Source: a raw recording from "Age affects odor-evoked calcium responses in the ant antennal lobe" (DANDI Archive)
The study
The authors image the antennal lobe of living clonal raider ants (Ooceraea biroi) given general odorants, alarm pheromones or paraffin oil solvent, to ask whether odour coding differs between young, nurse-like ants (about two weeks old) and older, forager-like ants (about two months old).

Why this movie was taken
It is one of many recordings, not chosen for what it shows. A 61-day-old worker is given 48% 4-methyl-3-heptanone (alarm pheromone), triggered from 2.4 to 7.4 s. GCaMP6s, in Orco-positive olfactory sensory neurons, reports calcium in their axons in the glomeruli. Right antennal lobe; up is lateral, right anterior, though the picture may be rotated or mirrored. Top row: mean of 4 planes 25-70 µm deep; bottom: 4 planes 85-130 µm deep. Left: fluorescence, contrast set per row. Right: change from the mean of the first 3 volumes (dark grey none, brighter a rise, black a fall). 40 volumes, 1.21 s apart, 0 to 47.18 s; 0.385 µm per pixel. Only 8 of 33 planes are used, so glomeruli elsewhere are missed. Planes are aligned in x and y only: depth shifts can cause flicker or lobe-wide mottling, and bleaching is uncorrected.

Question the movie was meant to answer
Does calcium in the glomeruli change around the odour pulse in this older ant and, if so, where, when and for how long?

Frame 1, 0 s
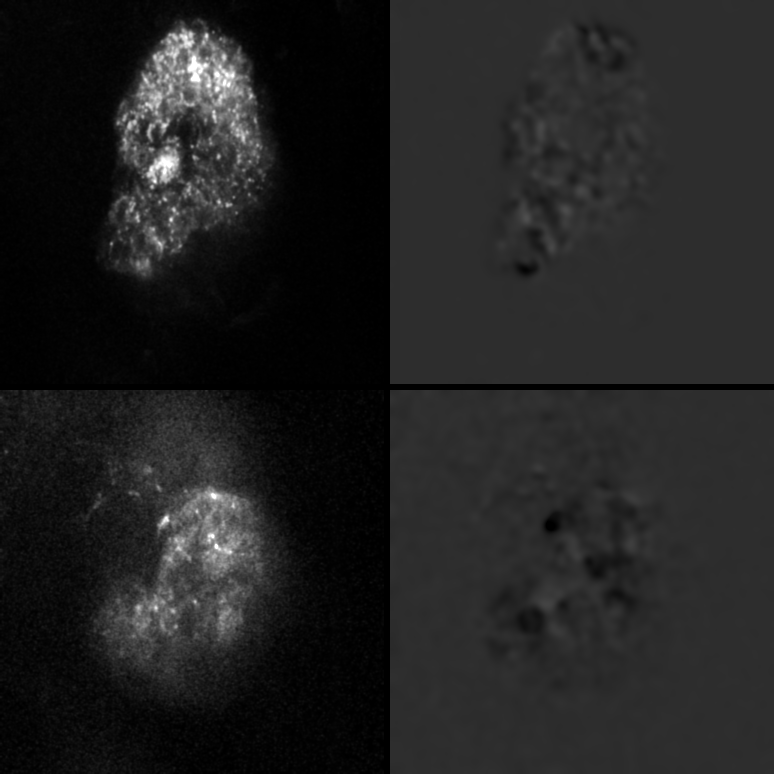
Olfactory sensory neurons in the antenna send their axons into this right antennal lobe, where axons expressing the same odorant receptor are generally thought to converge on one glomerulus and synapse onto projection neurons and local interneurons. Clonal raider ants have about 500 glomeruli, so the lobe is densely packed. Odorant opens receptor-Orco channels in the antenna, spikes travel down the axons, and calcium enters their terminals. GCaMP6s reports that presynaptic calcium, so it shows the lobe's input, not its output. The experiment asks which glomeruli the alarm pheromone 4-methyl-3-heptanone recruits in an old, forager-age worker, and for how long.

The lobe is now at rest, before the pulse. Resting GCaMP6s fluorescence outlines speckled axon terminals in the shallow planes, including one bright compact glomerulus beside a dark, axon-poor centre; the deeper planes are dimmer and hazier, with a few fibres next to the lobe. Resting brightness reflects expression and terminal density as well as calcium. A few small patches, clearest in the deeper planes, sit below the three-volume baseline. Their terminals may be less active now than in the next two volumes, through spontaneous firing, though a slight depth shift could do the same. No odour response can be read yet.

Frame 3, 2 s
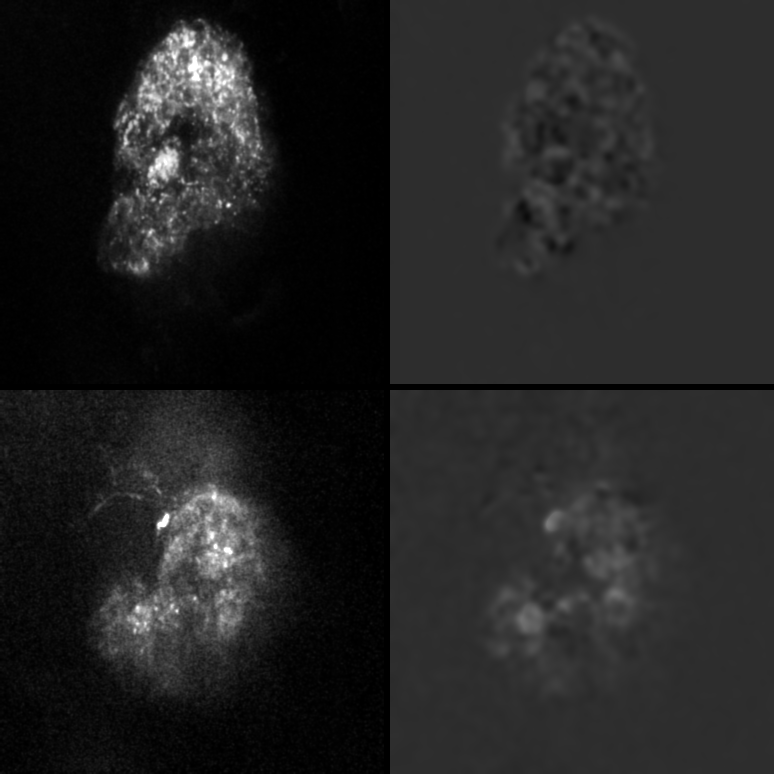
Terminals in several deep glomeruli brighten just as the pulse is triggered, but this is not yet a clear odour response. One compact round patch, a few neighbours and a bright fibre-like spot at the lobe edge were below baseline at 0 and 1 s and are now above it. Because this volume is part of the baseline, its rise helped create those earlier dips; that corrects my suggestion that the terminals were quieter only in the first volume.

A small depth shift probably contributes: a curved fibre beside the lobe looks more continuous, and looped axons near the shallow axon-poor centre have faded. Shallow terminals show mixed rises and falls, with no distinct recruited glomerulus. Spontaneous firing, or very early pheromone input if the deep planes were scanned after odour arrival, remains possible. Calcium driven by the pheromone should persist or grow in the same glomeruli over the next volumes.

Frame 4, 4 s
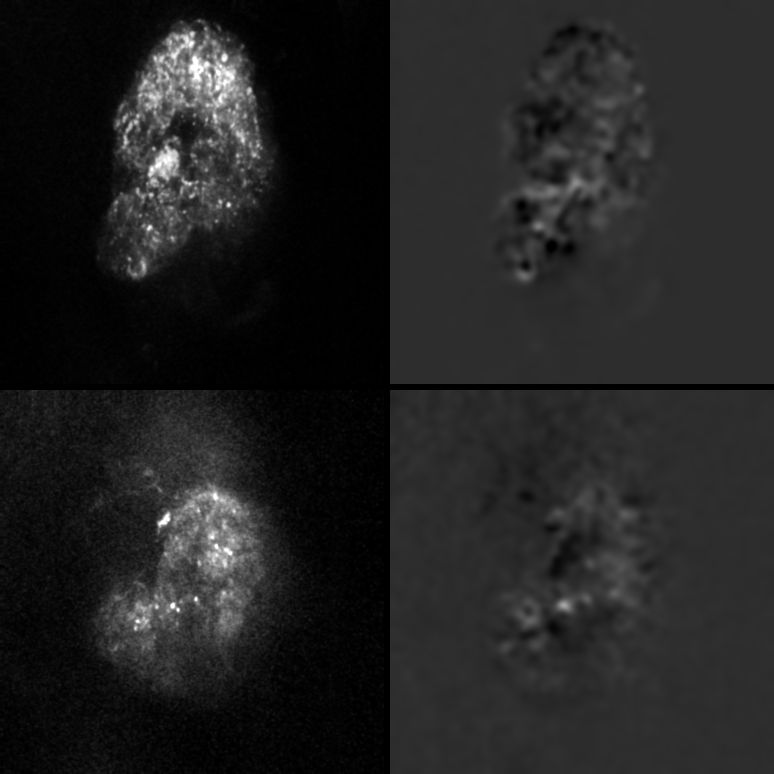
The pulse is now on, yet no glomerulus shows a clear pheromone response. The compact deep glomerulus that brightened at 2 s has not kept its rise: its centre is back near or below baseline inside a faint bright rim. Its neighbours have broken into small rises and falls, which weakens the idea that early pheromone input drove the 2 s signal.

The lobe has probably shifted in depth. The curved fibre beside it has faded again, a row of bright puncta between the deep glomerular groups stands out more, and shallow terminals show rises directly beside falls, including a band near the narrower end of the lobe. At that end, terminals now outline a small ring. In honeybees, sensory terminals mostly occupy the glomerular rim, so a new depth could reveal such rings without any calcium change.

The puncta were already slightly raised at 2 s, so real axonal calcium there remains possible. Odour may also still be reaching the antenna.

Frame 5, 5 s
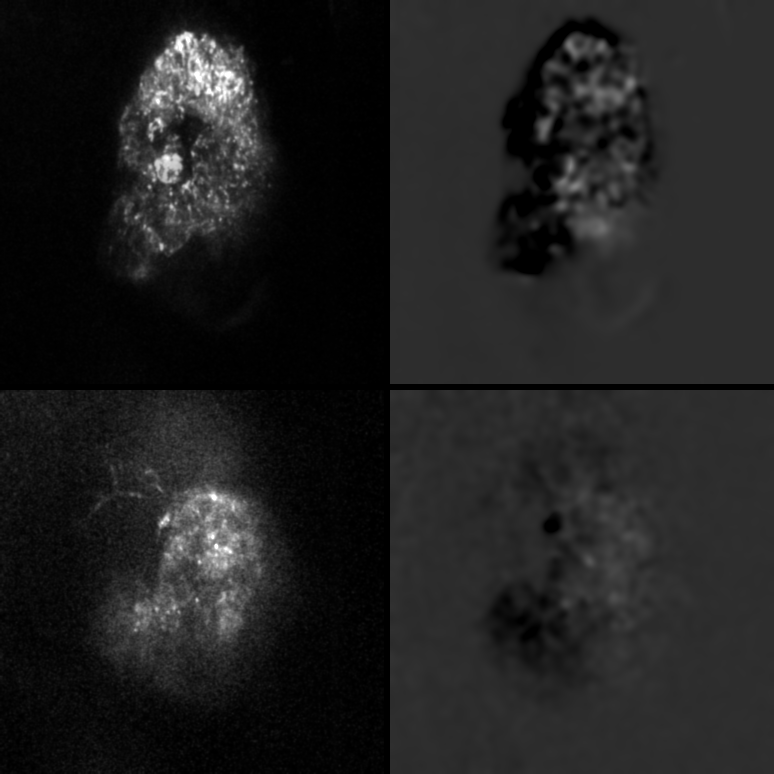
The whole antennal lobe has moved while the pheromone is on, and this hides any calcium response. Shallow terminals vanish along one flank, the tip and most of the narrower end, the axon-poor centre widens, and the bright glomerulus beside it becomes rounder and sharper. That glomerulus pairs a fall on one side with a rise on the other, as displaced terminals would. The broad falls therefore probably don't mean inhibition of sensory axons.

Deeper, the narrower end dims, as do the edge spot and the row of puncta, which weakens the case for pheromone-driven calcium in those puncta. Branching strands reappear beside the lobe; they could be axons or autofluorescent tracheae.

Muscle contraction or gut movement probably pushed the brain. Alarm could provoke this, but one movement cannot show it. A hazy shallow rise beside the narrower end, and a faint deep rise on the same side, could be tissue brought into these planes or real input. If the lobe settles back, rises that persist will be more convincing.

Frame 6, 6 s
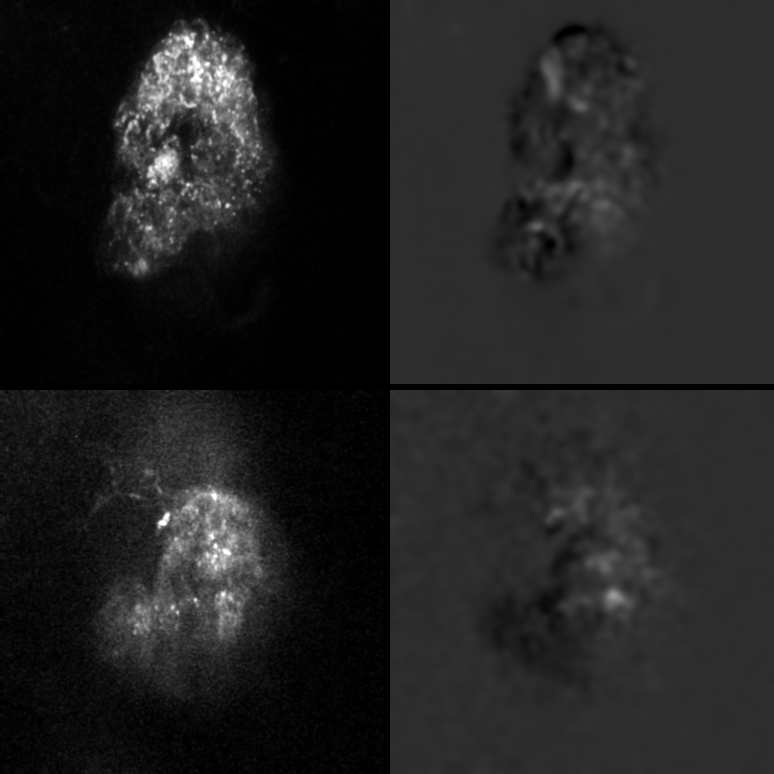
The lobe has mostly sprung back while the pheromone is still on, and the first plausible candidates for odour-driven calcium appear. Shallow terminals refill the flank and narrower end, so most of their losses at 5 s came from displacement rather than inhibition. Near the tip, an elongated shallow glomerulus is now about 19% above baseline. It lies close to a dark crescent that remains from the movement, so displaced terminals could explain it, but its sensory axons may be firing to the pheromone.

Deeper, one compact patch of terminals, at the near end of an elongated glomerular group and separate from the glomerulus that brightened at 2 s, rises above its surroundings by about 33%, with a weaker rise among the bright terminals of the main group. Earlier work in this ant found that alarm pheromones activate only a few glomeruli, so so small a set would not be surprising. But the edge spot also brightens again as the tissue returns, and the narrower end stays below baseline in both depth ranges, so depth could explain the deep rises. The hazy shallow rise has weakened, favouring moved tissue. Each site must outlast the settling to be convincing.

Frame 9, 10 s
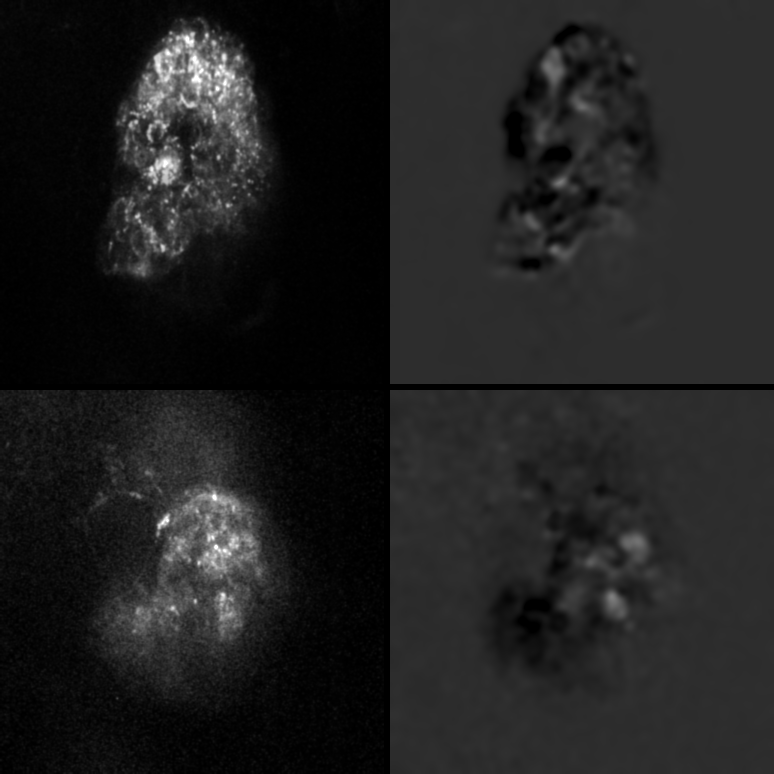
Sensory axons in a shallow glomerulus near the tip now look the most likely to have responded to the pheromone. Their elongated rise, roughly 18 by 7 µm, grew from about 19% at 6 s to 27% at 8 s, when the lobe was close to its baseline position and the adjacent dark crescent had nearly gone. It held at about 27% at 10 s although the lobe had moved again, so displacement alone explains it poorly. It outlasts the pulse by over 2 s, perhaps through lingering odour, continued firing or slow GCaMP6s decay.

A round patch on the outer flank of the main deep group is a second candidate. It built up from a faint rise at 7 s to about 24% at 10 s, even as the edge spot faded. The compact deep patch is less certain: it has stayed above baseline since 6 s, but it weakened at 7 s, strengthened at 8 s and weakened again at 10 s in step with the edge spot, as a shared depth shift would produce. Real input may lie beneath that flicker.

By 10 s shallow terminals form sharp rings, and deep falls lie beside rises. These, and the deeper dimming of the narrower end, probably reflect movement rather than inhibition.

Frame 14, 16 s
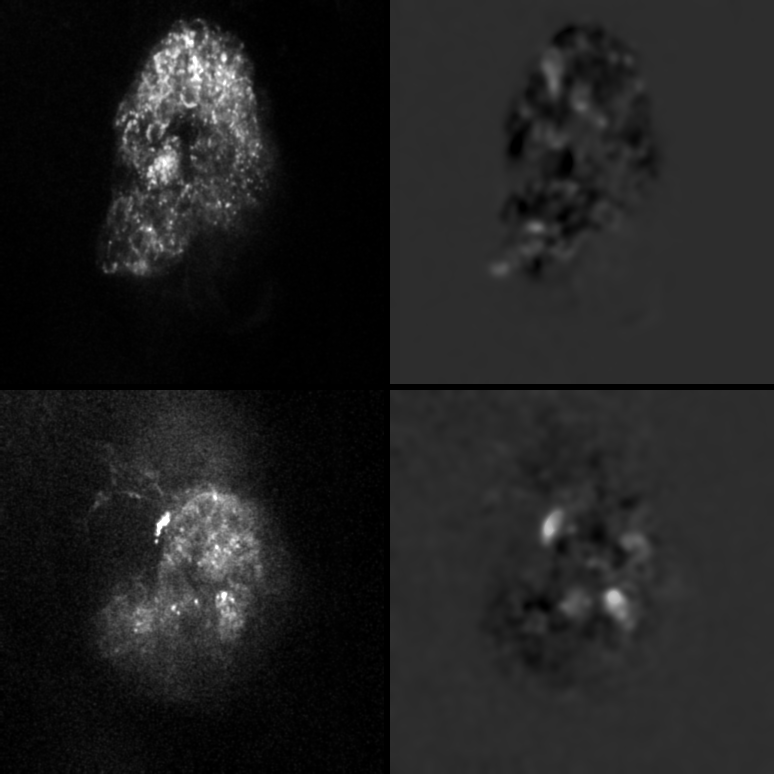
Sensory axons near the shallow tip still show raised calcium more than 8 s after the pulse, which strengthens that glomerulus as a candidate. Its rise peaked at about 31% near 11 s, stayed close to that to 13 s and has eased to about 20% by 16 s, through both settled and displaced volumes.

The compact deep patch instead climbed from about 39 to 57% between 13 and 16 s. Slow GCaMP6s decay could prolong a response but not make it climb, so lingering pheromone, renewed firing or a depth change must contribute. Depth is the likelier cause of the late gain: the edge spot flickered at 11 s, then brightened strongly at 15 and 16 s, as it has done during earlier movements.

The patch on the outer flank of the main group persists, but unevenly: it fell to about half its 10 s level by 12 s and was nearly restored at 15 s as the lobe settled, so position modulates it too. A hazier rise, clear from 11 s, overlies the puncta between the deep groups; its late start makes a direct odour response uncertain. The narrower deep end is returning toward baseline, and shallow falls have eased, as expected if tissue is settling.

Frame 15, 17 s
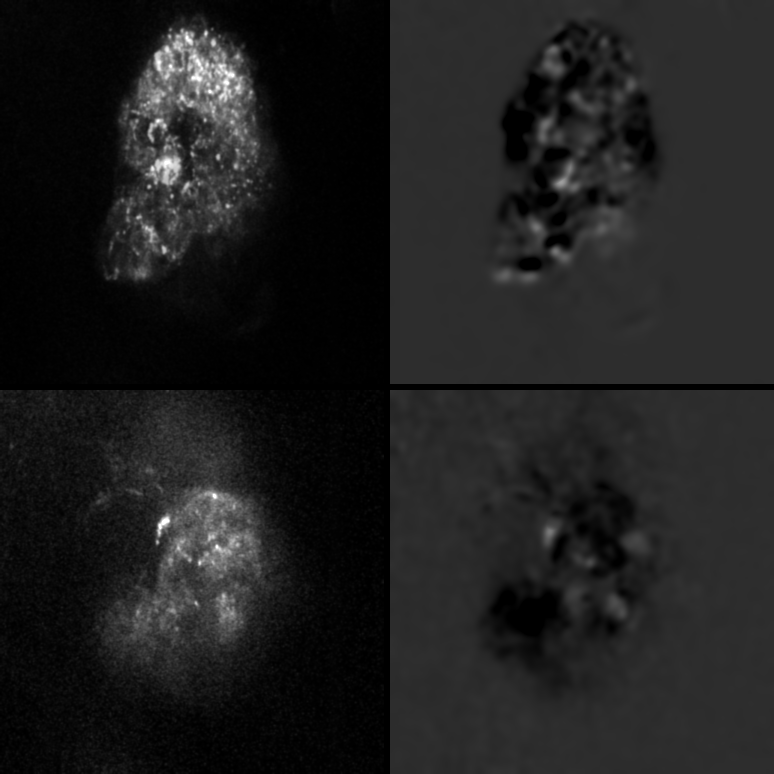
The antennal lobe has been displaced again, about 10 s after the pulse, so most changes since 16 s cannot be read as calcium. The pattern resembles 5 s: shallow flank terminals fall, the axon-poor centre widens, the bright glomerulus beside it becomes rounder, and a hazy rise returns beside the narrower end, supporting my moved-tissue reading of it. The broad deep fall at that end is therefore probably not inhibition. Recurrence this late suggests intermittent body movement, and weakens any special link to alarm.

The compact deep patch loses most of its rise in one volume, together with the edge spot and the bright puncta. Ending axonal firing could contribute, but the shared timing suggests depth inflated its gain at 15 and 16 s. It still stays above baseline among falling neighbours, as does the outer-flank patch, so lingering calcium in these inputs remains plausible. The shallow rise near the tip narrows onto a ring of terminals but keeps more than half its strength. That ring was already outlined at 10 s, and sensory terminals at a glomerular rim would themselves brighten as a ring, so its shape alone cannot tell exposure of a rim from calcium.

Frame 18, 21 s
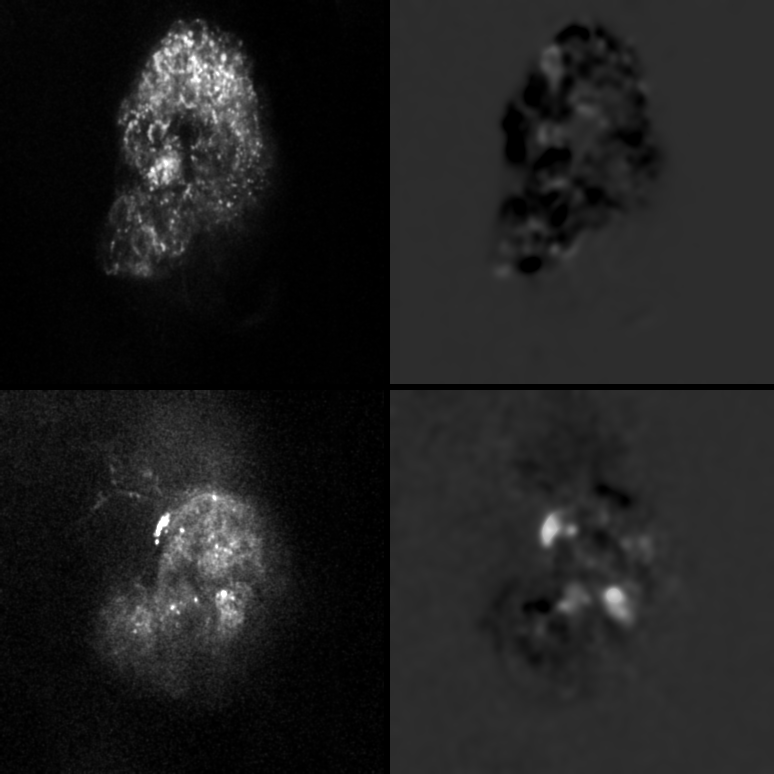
The antennal lobe stays displaced through 19 s and largely springs back by 21 s, showing how strongly position governs the apparent calcium signals. The broad fall at the narrower deep end mostly clears in that one step, so it was displacement rather than inhibition, and the hazy shallow rise beside that end disappears, as moved tissue should. The return is incomplete, since shallow flank terminals remain below baseline.

The compact deep patch brightens slightly at 19 s, then sharply at 21 s along with the edge spot and bright puncta. Its loss at 17 s was therefore mostly not an end to axonal firing. Lingering calcium may have been hidden and then re-exposed, but a resting depth that differs from baseline could also keep it bright more than 13 s after the pulse.

The outer-flank patch behaves differently: it fades through 19 s and remains only faint and broken after the return, which better fits a decaying sensory input. The rise over the puncta persists, though depth could contribute there too.

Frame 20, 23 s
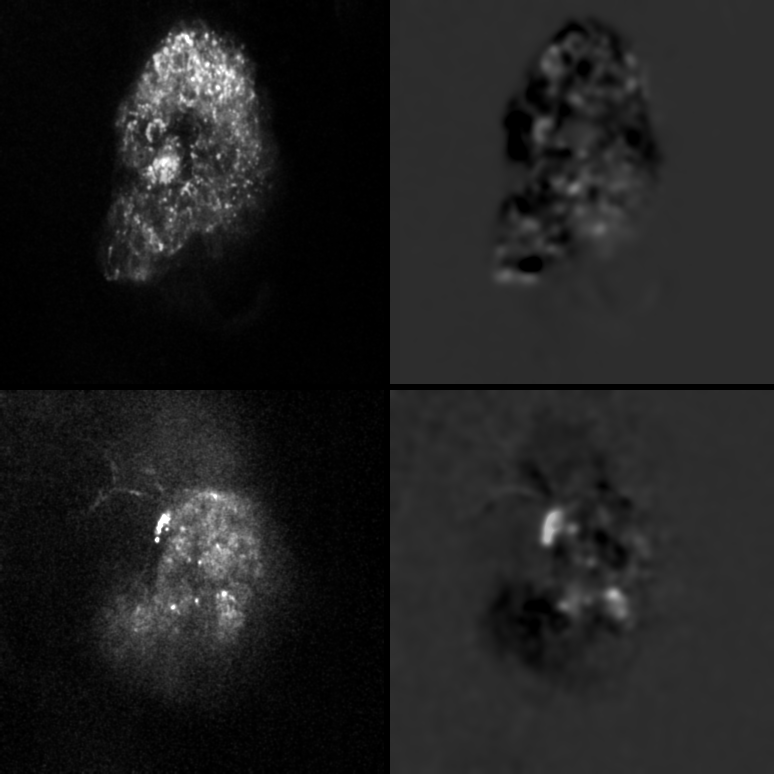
The antennal lobe is moving again rather than settling, about 15 s after the pulse. The deep narrower end falls well below baseline at 22 s and stays there at 23 s, while the hazy shallow rise returns beside the shallow narrower end. This pairing also came with the displacements at 5 and 17 s, so tissue moving through the imaged planes explains it better than inhibition of sensory axons plus a new response. This shift seems milder, because shallow flank terminals are not further depleted.

The compact deep patch halves at 22 s, from about 60 to 29%, and regains a little at 23 s, just as the edge spot dims and then recovers. That shared course points to depth rather than to sensory axons falling silent, though some decline of lingering calcium could be hidden in it. The outer-flank patch is now almost lost and the rise over the puncta is fading.

Near the shallow tip, the rise is down to about a third of its peak and forms a broken ring around a darker core. A rim of sensory terminals losing calcium would look like this, and so would a rim exposed by movement, so the ring neither supports nor rules out a pheromone response.

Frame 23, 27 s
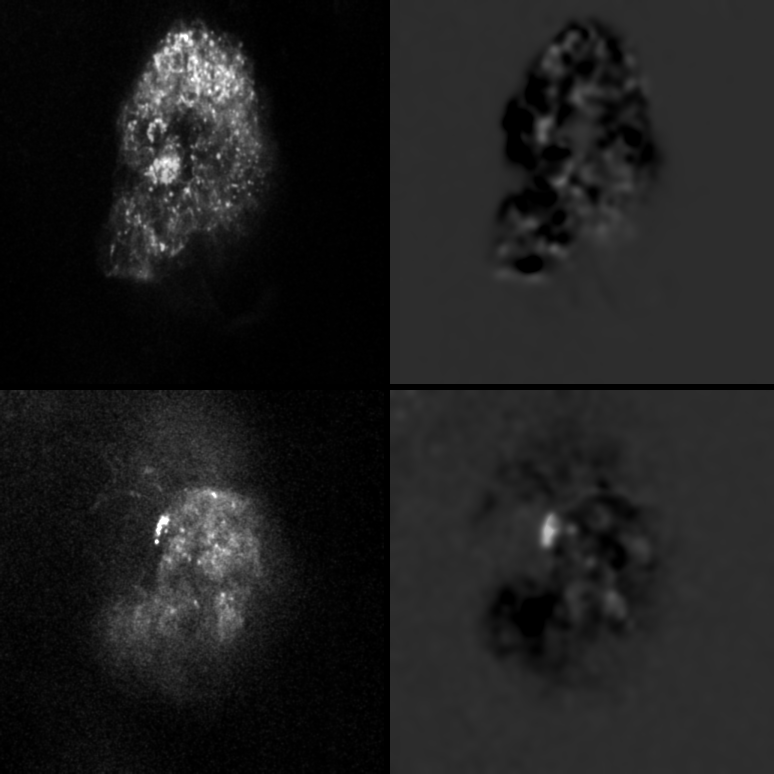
The antennal lobe briefly settles and then shifts again, about 20 s after the pulse, and the candidate pheromone inputs lose most of their signal. The sharpest shallow falls soften at 24 s, and by 25 s the hazy shallow rise beside the narrower end has gone. At 27 s that rise returns faintly, while shallow falls and the deep fall at the narrower end deepen together. The brief easing argues against bleaching alone, or lasting inhibition of sensory axons, although bleaching may add a slow downward drift.

The compact deep patch dims at 24 s, rebounds at 25 s and is only a faint streak by 27 s, when the neighbouring puncta also fade. Its axons could have stopped firing, but the rebound again follows lobe position. The edge spot stays bright though smaller, so it is an imperfect guide to depth for the patch. This patch's late brightness should therefore not be counted as response duration. The outer-flank patch shows no renewed input.

Near the shallow tip, the rise is almost gone by 25 s, although the lobe was then nearly as close to its baseline position as at 6 to 8 s, when the same terminals were 19 to 27% above baseline. That fits sensory calcium that has decayed better than it fits position.

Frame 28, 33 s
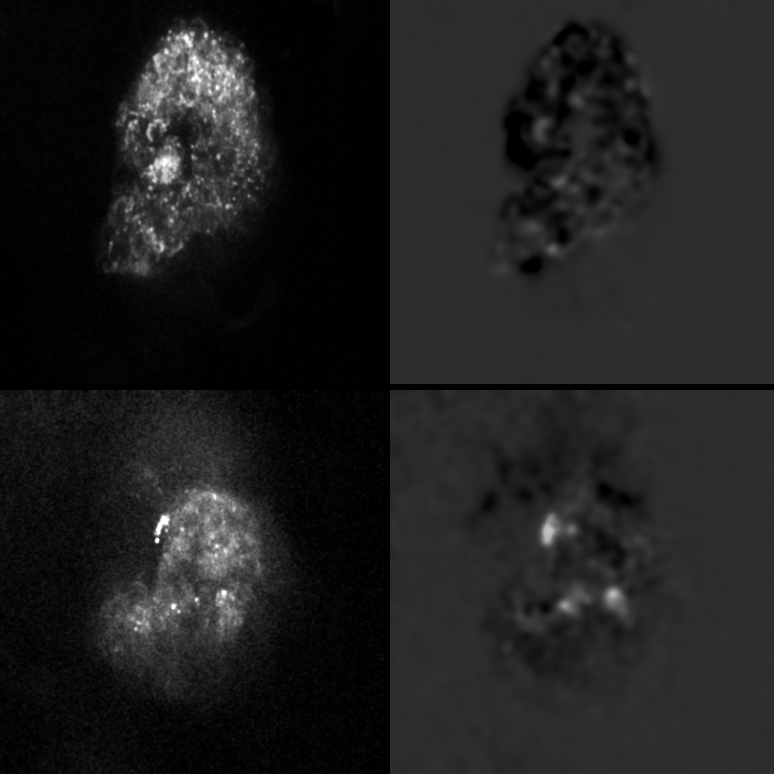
The antennal lobe keeps shifting and returning more than 20 s after the pulse, and the compact deep patch follows it. The patch rebounds sharply at 28 s as the deep narrower end recovers, fades through 31 s as that end stays low and the hazy shallow rise returns, then brightens at 33 s as both reverse. The rise over the puncta broadly follows, and at 33 s terminals in the narrower end even show small rises. Movement explains this shared pattern better than repeated bursts in separate sensory axons, although spontaneous firing could add to it. Swings this large so long after the odour mean an early response in this patch is possible but not established.

The deep tissue has also drifted lastingly: the strands beside the lobe, bright earlier, have faded to about a third of their starting brightness. That makes a lasting depth offset the likeliest reason that the edge spot stays bright throughout. The outer-flank patch shows only faint flickers, with no sustained renewed input. Shallow flank terminals remain below baseline, where bleaching may contribute.

